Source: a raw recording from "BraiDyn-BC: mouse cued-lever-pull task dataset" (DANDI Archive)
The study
25 mice were imaged over 15 sessions while learning to pull a lever with the right forelimb within 1 s of a tone and hold it for water; rest and anaesthetised sensory sessions were also recorded. The collection asks how cortex-wide activity relates to movement and to behavioural change during learning.

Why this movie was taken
It is an excerpt of training day 4 from one awake, head-fixed, water-restricted female (VG1-GC#127, VGluT1-Cre::Ai162, 196 days old). GCaMP6s in excitatory neurons reports population calcium, not single cells, across dorsal cortex through intact skull. Olfactory bulbs are at top, visual cortex at bottom, left hemisphere on the left. Left panel: blue-excited fluorescence. Right panel: blue minus violet dF/F against each pixel's 25th percentile in this clip, -6.6% (black) to +24.6% (white); some blood-flow signal remains on vessels. Nine raw frames are averaged per frame, about 0.3 s apart, for 0 to 59.4 s, so faster changes are blurred. Scale not recorded. Tones (0.2 s): 3.9 s (missed), 10.2 and 27.9 s (successful pulls); water: 10.5 and 28.3 s. The lever was also pulled at other times, from 5.1, 19.2, 22.7, 34.6, 38.8, 43.6, 47.3, 51.1, 56.2 and 58.0 s. The clip was not chosen for its content and may be uneventful.

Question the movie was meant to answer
Does activity across dorsal cortex change around tones, lever pulls, licking and water, and if so where and when?

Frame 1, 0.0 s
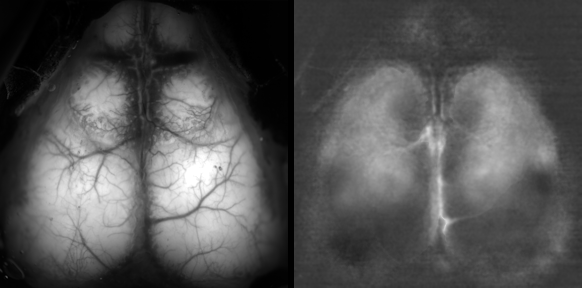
The dorsal cortex is being filmed in an awake mouse, with the frontal motor areas behind the olfactory bulbs, somatosensory cortex further back and to the sides, retrosplenial cortex along the midline and visual cortex at the rear. GCaMP6s brightens when calcium enters firing excitatory neurons, so each patch sums the spiking and neuropil activity of many cells, trailing them by hundreds of milliseconds. In other mouse work, motor and somatosensory areas are linked by reciprocal and callosal connections, and spontaneous movements such as whisking or licking engage much of this sheet. The session will test how a tone, a right forelimb pull (controlled mainly by left motor cortex) and water alter that ongoing activity.

Before the first tone, the cortex is already active: lateral frontal and somatosensory territories in both hemispheres sit about 11–13% above their low-activity reference, while a medial frontal patch on each side, retrosplenial cortex and most of visual cortex stay closer to it. The lever is recorded as pulled at 0.0 s and the lick sensor as touched at 0.1 s, so the clip probably opens at the end of a pull-and-lick bout, and slow calcium decay may prolong what remains. The near-symmetry fits orofacial and body movement better than a right forelimb command alone. The bright sagittal sinus and its draining veins probably reflect uncorrected blood-volume or oxygenation changes, not neuronal firing.

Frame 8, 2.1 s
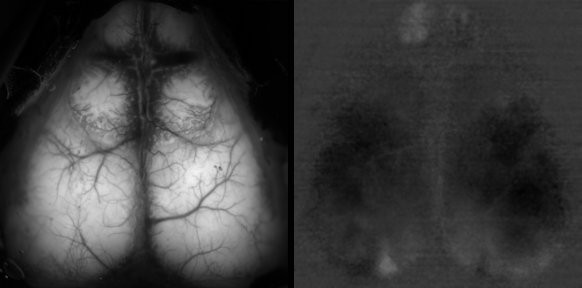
Frontal and somatosensory cortex fall quiet together in both hemispheres as a pull-and-lick bout ends. After the lever and lick contacts of 0.0–0.1 s, GCaMP6s holds at 0.3 s, drops steeply from 0.6 to 1.2 s and lies below the low-activity reference by 2.1 s. A patch on each side, probably limb or trunk somatosensory cortex, fades last. No tone is involved, and the load sensor also falls to one of its lowest levels after 2 s, so the simplest reading is that a shared movement-linked drive was withdrawn; GCaMP6s decay makes the drop in firing look slower. Imperfectly subtracted blood absorption could deepen the dip.

The olfactory bulbs do the opposite, brightening from 0.6 s to a peak near 1.2 s and fading by 2.1 s, with the left outlasting the right. This is probably mitral and tufted cell input from sniffing or an odour. Posterior visual cortex also stays locally active, mainly on the right, so the quieting is not global.

The sinus signal is nearly gone by 0.6 s, before the cortical decline finishes. It fades as licking stops, while the brain image hardly shifts, so a quick change of venous blood with the movement is more likely than displacement.

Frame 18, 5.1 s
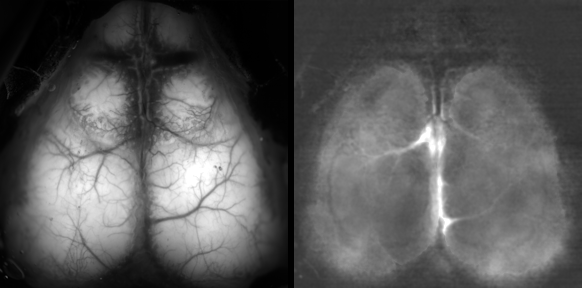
Cortex passes from quiet to broadly active late after the tone, as the mouse starts to lick and pull. Until 4.5 s the low persists, deepest first in limb or trunk somatosensory cortex and then also more laterally, in probable whisker cortex. The right lateral cortex brightens briefly at 2.7–3.0 s, so local activity continues within the lull.

The 3.9 s tone draws no cortex-wide response by 4.5 s. A posterolateral spot brightens on both sides, more on the right, near auditory or lateral visual areas, but a faint precursor at 3.6 s makes a purely tone-evoked origin doubtful. Both olfactory bulbs dip after the tone, perhaps from altered sniffing.

Between 4.5 and 5.1 s, GCaMP6s rises across both hemispheres. The rise is already under way in the 4.8 s frame, as lick contacts begin (4.9 s) and before the lever moves (5.1 s), so it cannot be assigned to the pull alone. It is strongest in right visual cortex and in left forelimb somatosensory cortex, which briefly leads the right (12% against 8% at 5.1 s) without a clear left motor dominance. This fits arousal, licking and whole-body movement about 1 s after the tone, with no reward delivered. The sinus and its veins brighten equally abruptly while the image hardly shifts, so blood signal probably inflates the rise.

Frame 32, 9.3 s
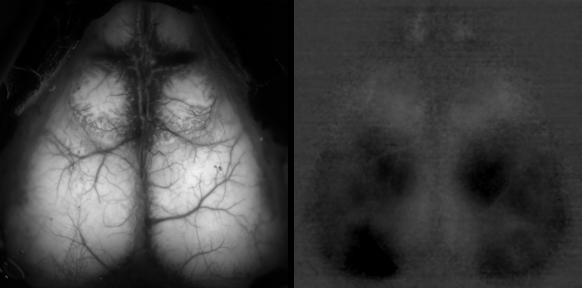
The cortex's response to the pull becomes a frontal and somatosensory wave that lasts about as long as the licking, and then a separate brief burst follows. As posterior visual cortex fades, GCaMP6s climbs in lateral frontal and somatosensory areas on both sides, peaking around 6.6–7.2 s, strongest in right lateral cortex. The lever stays pulled until 6.5 s and lick contacts continue to 7.0 s, so orofacial and body movement with its sensory feedback probably sustains the wave; a one-sided forelimb command would favour the left, and no water was delivered. The sinus fades by 7.2 s while cortex stays bright, so the wave is not simply blood signal.

By 8.1 s the wave has almost gone. At 8.4 s paired frontal and far-lateral patches switch on anew, the lateral pair rising from about 3% to 10%, with no tone, pull or lick contact. The far-lateral site matches where stimulating the right whiskers of this mouse under anaesthesia drove the left hemisphere, so these are probably whisker somatosensory and motor cortex, and spontaneous whisking is a reasonable guess. At 9.0 s activity moves to frontal and midline cortex, and by 9.3 s limb or trunk cortex is again deeply low. Left visual cortex falls further than right; local suppression or residual blood absorption could explain it.

The olfactory bulbs dip at 5.7 s and brighten at 7.2–7.8 s, after licking ends, probably with changing sniffing.

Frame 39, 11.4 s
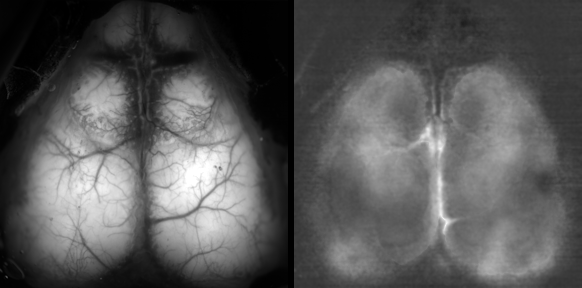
Cortex switches from deep quiet to broad activity as the mouse makes its first rewarded pull. The lull first deepens in limb or trunk and lateral somatosensory cortex. These areas are only slightly recovered at 10.2 s, but by 10.8 s GCaMP6s is high across frontal and somatosensory cortex on both sides. The missed tone drew no such response until licking and a late pull, so movement probably matters more than sound, although here tone (10.2 s), pull, first lick and water (all about 10.5 s) fall too close together to separate. The medial frontal patches stay relatively dim.

Somatosensory patches on both sides, probably limb cortex, strengthen through 11.4 s to nearly equal levels (about 11%). The left one stands out more from its surroundings, but without a real left excess it gives no sure sign of feedback from the right forelimb. Visual cortex brightens on the right first, then the left. The sinus and its veins brighten again as licking starts, so blood signal probably inflates the onset.

A right posterolateral brightening at 9.9 s, before the tone, further weakens a tone-evoked reading of the earlier spot.

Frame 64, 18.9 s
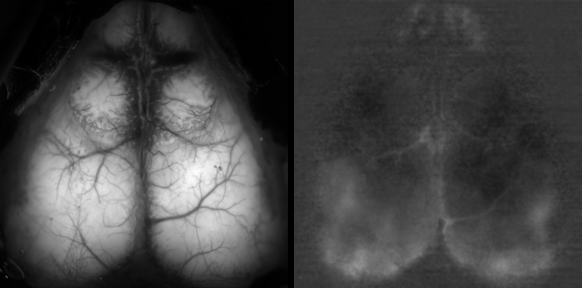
Frontal and somatosensory cortex settle to a lower plateau while the lever stays pulled, then mount a second bilateral wave around a new bout of licking. The lever is recorded as pulled from 10.5 to 16.1 s and lick contacts continue to 14.3 s; over this time GCaMP6s falls to about half its peak, with limb or trunk somatosensory patches lingering while visual cortex dips at 13.2–13.5 s. Activity rebuilds by 15.0 s and peaks at 15.6–16.2 s in orofacial and forelimb somatosensory cortex (18–20%), around the lick contacts of 15.5–15.9 s and the end of the pull. Consummatory licking, forelimb hold and release, and body movement are all likely contributors. At 16.5 s left frontal and forelimb cortex exceed the right by about 3 percentage points, a modest bias that would suit right forelimb release but could also be orofacial.

The sinus is brightest at 15.6 s with the licks and dark by 16.5 s, while cortex stays active, so the later wave is not sinus signal spreading over cortex. The olfactory bulbs brighten at 12.6 s, and again from 15.0 to 17.7 s with a brief dip just after the licks, probably through sniffing.

By 18.9 s frontal and medial somatosensory cortex are quiet, while visual and posterolateral cortex brighten. This front–back split comes just before lick contacts at 19.0 s and the 19.2 s pull, but one instance cannot show preparation.

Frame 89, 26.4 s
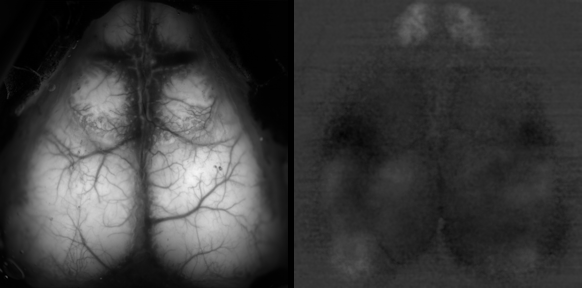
The cortex repeats its movement-linked sequence after the 19.2 and 22.7 s pulls, with no tone or water, so neither is needed to recruit these areas. Licking accompanies both pulls (19.0–20.1 and 22.6–24.3 s), so the pull alone cannot be credited. By 20.1 s, GCaMP6s is high in frontal, somatosensory and visual cortex on both sides. After the second pull, cortex is only weakly active at 22.8 s apart from left visual cortex, but lateral frontal and somatosensory areas are strongly active by 24.0 s. Both times activity then recedes to medial somatosensory patches, probably hindlimb or trunk cortex (21.3 and 25.2 s). After the second wave these patches climb to about 17% at 24.9 s while frontal cortex fades, so they are newly recruited rather than merely slow to decay; postural movement and its feedback are a plausible cause.

In the first wave the left medial patch exceeds the right (about 10% against 6% at 20.1 s), the side expected for the right limbs, but the second wave is nearly symmetric. The medial frontal patches stay dimmer.

The sinus is already bright at 22.8 s, as licking starts and before the main cortical rise, so it is not driven by that wave. The olfactory bulbs dip around each pull and brighten at 21.3 and 25.2 s, probably as sniffing changes. By 26.4 s cortex is quiet again, lowest laterally.

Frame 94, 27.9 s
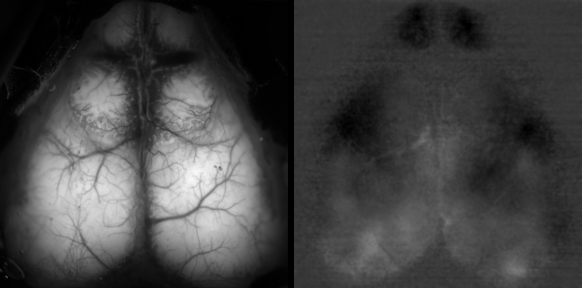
Cortex splits into opposed networks before the second rewarded trial. From 26.7 to 27.3 s, GCaMP6s falls in frontal-lateral and somatosensory cortex on both sides, while strips beside the midline (probably medial motor, cingulate and retrosplenial cortex) and visual cortex brighten. The rise begins in right lateral cortex at 26.7 s, reaches right posterolateral and midline areas at 27.0 s, and is bilateral by 27.3 s. In other mouse work, midline and visual areas often fluctuate together and against somatomotor cortex, so this is probably a spontaneous state of quiet wakefulness.

The tone comes only at 27.9 s, so it cannot have caused the split. The front–back pattern of 18.9 s now recurs before a second pull, but an unpredictable tone would argue against specific preparation. The sinus and a right posterior vein stay relatively dark at 27.3–27.6 s, so the posterior rise is not simply vessel signal.

By 27.9 s the lateral low is easing, with no obvious tone response yet. A left vein brightens, perhaps as movement begins. The olfactory bulbs drop by 26.7 s and stay low, probably with altered sniffing.

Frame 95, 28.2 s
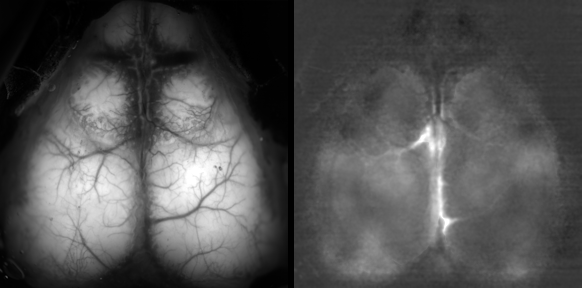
Somatosensory cortex comes out of its low within about 0.3 s of the tone, as the mouse makes its second successful pull. GCaMP6s rises in lateral patches on both sides, probably orofacial or neighbouring somatosensory cortex, and in a more medial left patch, probably limb cortex, which outshines its right counterpart (11% against 7%). That left bias fits right forelimb movement and feedback, but the tone and pull are too close to separate, and lick contacts have already begun at 28.0 s. Licking thus precedes the water (about 28.3 s), so reward is unlikely to have started the rise, although this frame includes its delivery.

Frontal cortex lags: its left lateral part is still low, so no motor-cortex lead is visible, although averaging could hide one. Left visual cortex stays active while the right posterior focus fades. The olfactory bulbs recover most of their dip, probably as sniffing changes.

The sinus and adjoining veins brighten abruptly, as at earlier lick onsets. The image shifts by well under a pixel, so a venous blood change with the movement is more likely than brain displacement; it may inflate nearby cortex.

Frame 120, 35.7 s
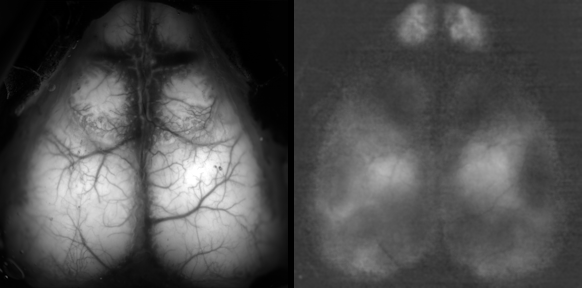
Frontal and somatosensory cortex stay engaged in both hemispheres for about five seconds after the rewarded pull, as long as the mouse keeps the lever pulled (28.3–33.8 s) and licks (28.0–33.2 s). GCaMP6s is high by 29.4 s, with left lateral frontal cortex now recruited and a sharper left limb focus, while visual cortex is lower. Activity eases at 30.6 s to medial and lateral somatosensory patches, then rebuilds by 31.8 s without a new tone, inside the same pull-and-lick bout, much as a second wave followed the first reward. Licking and swallowing would fit the lateral patches if they are orofacial cortex, and the left medial patch, slightly above the right, would suit the right forelimb holding the lever; the overlap prevents assigning either. Dark posterolateral visual foci at 31.8 s suggest suppression or residual blood absorption.

From 34.2 s, just before the next pull and lick at 34.6 s, activity shifts to far-lateral and posterior cortex, strongest at the right rear. The sinus is still relatively dim then, so vessel signal is an unlikely cause. By 35.7 s it has receded to the medial limb or trunk patches, as after earlier pulls.

The olfactory bulbs peak at 34.5 s, probably through sniffing, so their dip around pulls is not consistent.

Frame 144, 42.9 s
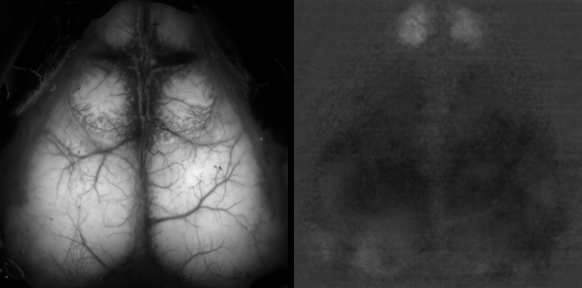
Cortex alternates between a posterior, visual-dominated state and movement-linked frontal and somatosensory activity, with no tone or water. By 36.6–36.9 s, GCaMP6s has fallen in lateral frontal and somatosensory cortex while visual cortex is bright, more on the right (about 14%), as the load sensor reads little movement. The large right posterior vein stays dark against it, which favours neural activity over vessel signal. The split weakens slowly but is still present at 38.4 s (right visual cortex about 7%), ending only when licking and the 38.8 s pull begin. It hardly reappears at 42.9 s, just before the next pull, so it looks more like a resting state than specific pull preparation.

Around the 38.8 s pull, medial somatosensory and frontal areas recover on both sides by 39.3 s. Left forelimb somatosensory cortex exceeds the right by about 3 percentage points for under a second, a side that suits the pulling limb, but other areas are symmetric. At 40.5 s, paired far-lateral foci are brightest, perhaps orofacial or secondary somatosensory cortex; the right one was low at 36.9 s. Sinus signal lasts through 40.8 s, as do the lick contacts (38.7–40.7 s), and is gone by 41.7 s while lateral cortex remains active. By 42.9 s somatosensory cortex is low again.

The olfactory bulbs dim before the pull, stay low through early licking and rebound by 41.7 s, probably with sniffing.

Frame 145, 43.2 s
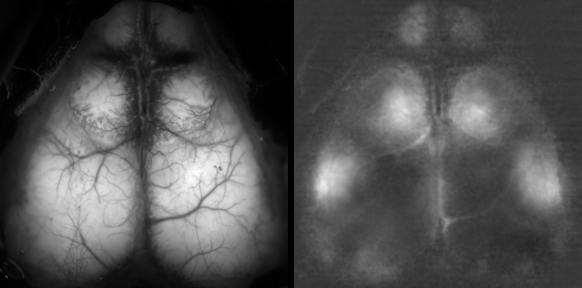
Motor and far-lateral somatosensory cortex switch on together in both hemispheres within about 0.3 s, as lick contacts begin (43.3 s) and shortly before the pull recorded at 43.6 s, with no tone or water. GCaMP6s leaps from the lull by about 15–17% into four compact foci: a frontal pair, probably motor cortex, and a far-lateral pair. The left far-lateral focus lies where right whisker stimulation drove this mouse's cortex under anaesthesia, so the pair is probably whisker cortex. In other mice, self-generated whisking activates barrel cortex mainly through whisker thalamus and secondary somatosensory cortex rather than through motor cortex (PMC10860602), so the pairing more likely reflects a shared bilateral whisking or facial movement than motor cortex driving its partner. Frame averaging hides which area leads.

The medial limb or trunk cortex between them stays low, and neither side clearly dominates, so a right forelimb command alone is unlikely. The early frontal rise could still include preparation, or movement begun before the lever registered it. A similar but weaker four-patch pattern appeared at 8.4 s without any pull or lick.

The sinus and veins begin to brighten with the licks, but the image does not shift measurably and thin vessels cannot explain the broad foci. The olfactory bulbs hardly change.

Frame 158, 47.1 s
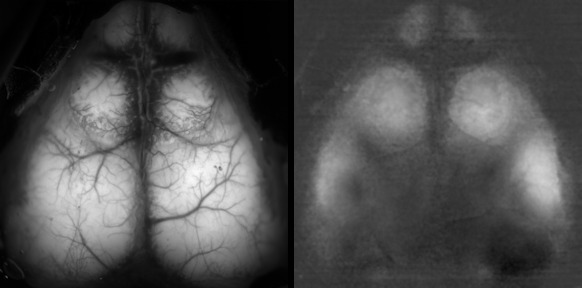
Motor and far-lateral somatosensory cortex give a brief burst around the 43.6 s pull, hand over to a wider movement network, fall silent, then repeat the burst before the next pull. By 43.8 s the far-lateral pair has dropped from 15% to 3%, about as fast as GCaMP6s can report (half-decay 0.36–0.65 s in other transgenic cortex, PMC4177405), so its firing was probably short; the frontal pair fades more slowly into the wider wave. By 45.0 s lateral frontal and adjoining somatosensory cortex are active on both sides, while the medial frontal pair and former far-lateral foci are dimmer. Activity recedes towards the limb or trunk patches at 45.9 s, as after earlier pulls, and by 46.5 s cortex is deeply low, darkest laterally.

The frontal and far-lateral pairs begin to lift at 46.8 s and are bright by 47.1 s, right lateral cortex strongest, with no tone or water. The first lift clearly precedes the 47.3 s pull and the lick contacts from 47.4 s. The sinus stays dark, so vessel signal is an unlikely source. This supports a recurring whisking or movement-initiation event; preparation cannot be told from a facial movement that starts before the lever moves.

The olfactory bulbs dip at 44.4 s and rebound by 45.0 s, probably with sniffing.

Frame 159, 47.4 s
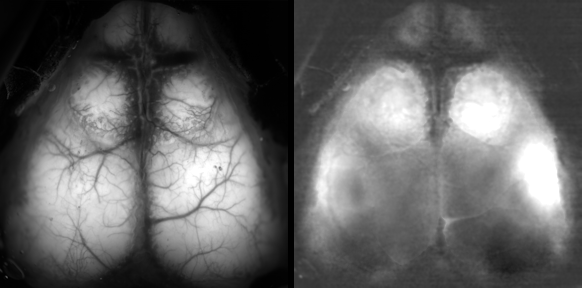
Motor and lateral somatosensory cortex intensify the same four-focus burst as the lever is pulled at about 47.3 s, so the activity that began by 47.1 s builds through the pull rather than starting with it. GCaMP6s climbs in both frontal areas and the far-lateral pair, most on the right, where it reaches the display ceiling and hides the true peak. The right hemisphere is on the same side as the pulling limb, so this bias argues against a right forelimb command as the main source; bilateral whisking or facial movement, stronger on the left face, is a better guess.

Medial somatosensory and midline cortex rise only modestly, as activity begins to spread. The right posterior visual focus stays low, and a small left lateral patch remains dim within its active surround, so recruitment is selective.

The sinus and right posterior vein brighten only now, after the foci appeared. Brain motion or blood signal may therefore add to the diffuse rise, but did not start the burst.

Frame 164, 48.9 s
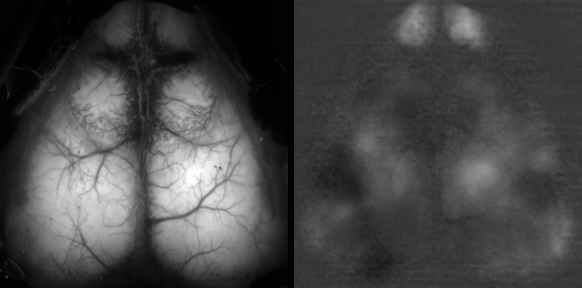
Cortex passes from the four-focus burst to a somatosensory-weighted network, then to the paired medial limb or trunk patches. By 47.7 s GCaMP6s in the frontal and far-lateral foci has fallen by about half. By 48.3 s activity rebuilds in forelimb and medial somatosensory cortex on both sides, while lateral frontal cortex merely holds its level; the medial patches, modest during the burst, reach about 9% on the left and 14% on the right. This rise shows new recruitment there, so slow decay cannot alone explain the recurring end-stage; postural movement and its feedback are a plausible cause, as licking ends at 48.3 s. The patches outlast the sinus signal of 48.3 s, and the right one stays strongest at 48.9 s, again not the side expected for right forelimb control.

Lateral cortex just behind the fading foci turns low, perhaps through suppression or blood absorption after strong activity. The olfactory bulbs brighten from 48.3 s, probably with sniffing.

The drop by half in 0.3 s is slightly faster than the GCaMP6s half-decay quoted earlier, so a growing blood absorption may have sharpened it; the image shifts by only about a tenth of a pixel, too little for displacement to have produced foci this broad.

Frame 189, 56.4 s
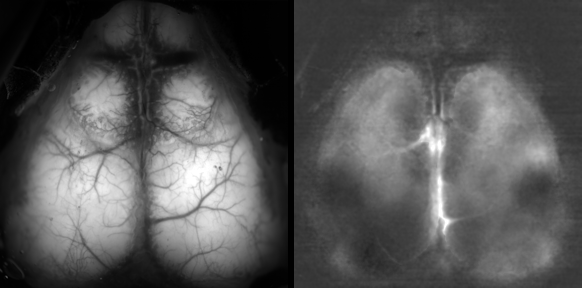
Cortex passes through two more lull-to-activity cycles, each around licking and a pull without tone or water, with a brief pull-free event between them. At 50.1 s lateral somatosensory cortex is deeply low on both sides while midline cortex stays nearer its reference. As licking and the pull start at 51.1 s the sinus and veins brighten while GCaMP6s rises only modestly at first. By 51.9–52.8 s frontal and somatosensory cortex are broadly active, joined by visual cortex as the sinus fades. A neuronal wave probably sustained by orofacial and body movement and its feedback fits this separation.

By 54.0 s mainly left visual cortex remains active. At 54.3–54.6 s frontal and far-lateral foci flicker up on both sides (about 4–5%, more on the right), and at 54.6–54.9 s midline strips, probably cingulate and retrosplenial cortex, brighten beside low limb cortex. The same order occurred at 8.4–9.0 s, and again there is no pull or lick, so this whisker-motor pattern does not need a lever movement. At 55.2 s the limb or trunk patches and both visual areas are deeply low, so the posterior-active state does not precede every pull.

Activity rises from 55.5–55.8 s, with lick contacts from 55.6 s and before the 56.2 s pull, and frontal and lateral somatosensory areas are high on both sides by 56.4 s. Neither wave clearly favours left motor cortex, though left forelimb somatosensory cortex leads slightly at each onset. The olfactory bulbs brighten at 52.8 s and dip at 55.2 s, probably with sniffing.

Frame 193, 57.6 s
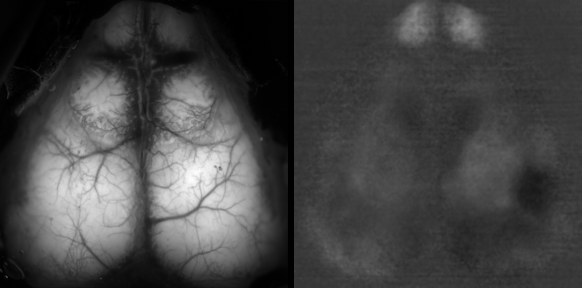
Frontal and somatosensory cortex finish the wave around the 56.2 s pull within about 1.5 s, passing again through the medial limb or trunk patches. As the sinus fades from 56.7 to 57.0 s, GCaMP6s stays high laterally and rises in these patches, most on the right, so motion or vessel signal cannot explain this recruitment. Frontal cortex fades first, leaving the right patch brightest at 57.3 s and only faint at 57.6 s. Postural movement and its feedback remain a plausible cause; the right bias again does not fit a right forelimb command alone.

The medial frontal patches stay dim throughout, unlike in the four-focus bursts. A right lateral focus remains low and darkens further, perhaps through local suppression or residual blood absorption.

The olfactory bulbs brighten from 57.0 s as cortex quiets, probably through sniffing. At 57.6 s, 0.4 s before the next recorded pull, neither a motor burst nor a strong posterior-active state has appeared, so neither reliably precedes pulls at this lead.

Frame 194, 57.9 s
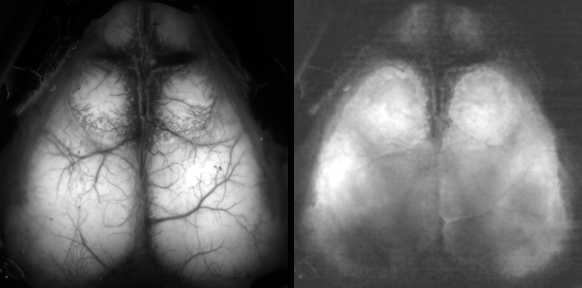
Motor and lateral somatosensory cortex again fire a strong four-focus burst, rising from near-quiet to about 20% within 0.3 s around the 58.0 s pull, with no tone or water. GCaMP6s climbs in both frontal areas, including the medial patches that stayed dim during the previous wave, and along lateral cortex. Averaging includes the pull and the first lick contacts (58.1 s), so preparation cannot be separated from movement.

This time the left side leads in strength: left frontal cortex is slightly brighter and the left lateral focus reaches the display ceiling. That side suits right forelimb movement, but the lateral focus is probably whisker or orofacial cortex, and the 47.4 s burst favoured the right. A bilateral facial movement of varying side bias, with a forelimb contribution, is a better guess.

Medial limb or trunk cortex rises less, and left visual cortex stays low while the right brightens. The image shifts by only about a tenth of a pixel and the sinus does not brighten strongly, so the broad foci remain mainly neuronal. The olfactory bulbs dim, probably as sniffing changes.

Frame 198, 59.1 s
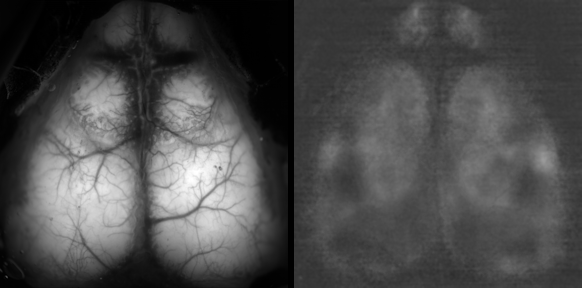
Motor and lateral somatosensory cortex carry the four-focus burst through the 58.0 s pull, then lose about half of it within 0.3 s. At 58.2 s GCaMP6s is still high in both frontal areas and the far-lateral foci (about 22%), and right visual cortex has brightened. By 58.5 s it is down to 11–13%, again suggesting brief firing; a drop this quick is at the limit for GCaMP6s, so growing blood absorption may have helped.

The sinus and its veins peak at 58.2 s, during the lick contacts of 58.1–58.9 s, and then fade along with cortex. They reach little more than half the cortical peak and stay confined to vessels, so they cannot explain the broad foci.

The lateral activity shrinks to compact foci, with the right now outlasting the left. The left lead at 57.9 s was therefore temporary, which weakens a right forelimb explanation. Limb or trunk cortex simply declines, from about 12% to 6% by 59.1 s, without the clear late recruitment seen at 48.3 s. Cortex medial and posterior to the foci turns low, perhaps through suppression or blood absorption.

The olfactory bulbs dim at 58.5 s and rebound by 59.1 s, probably with sniffing.

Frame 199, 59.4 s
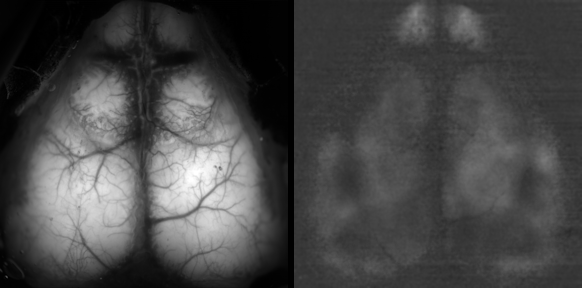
Frontal and somatosensory cortex continue to wind down after the 58.0 s pull, now that licking (to 58.9 s) and the pull (to 59.1 s) have ended. GCaMP6s fades in both frontal areas, in the compact far-lateral foci and in left limb or trunk cortex. The right limb or trunk patch loses least (about 6% to 5%, against 6% to 3% on the left), so it is again among the last areas standing. It is not rising, however, so slower decay is enough to explain it, and no late recruitment like that at 48.3 s is shown. A right forelimb command would not predict this side; residual posture or its feedback is a plausible guess.

The low areas just medial to the lateral foci persist as their neighbours fade, which fits slow blood absorption or lasting suppression. The olfactory bulbs brighten further on both sides as cortex quiets, as after several earlier waves, probably through sniffing. The clip ends before cortex reaches a full lull.

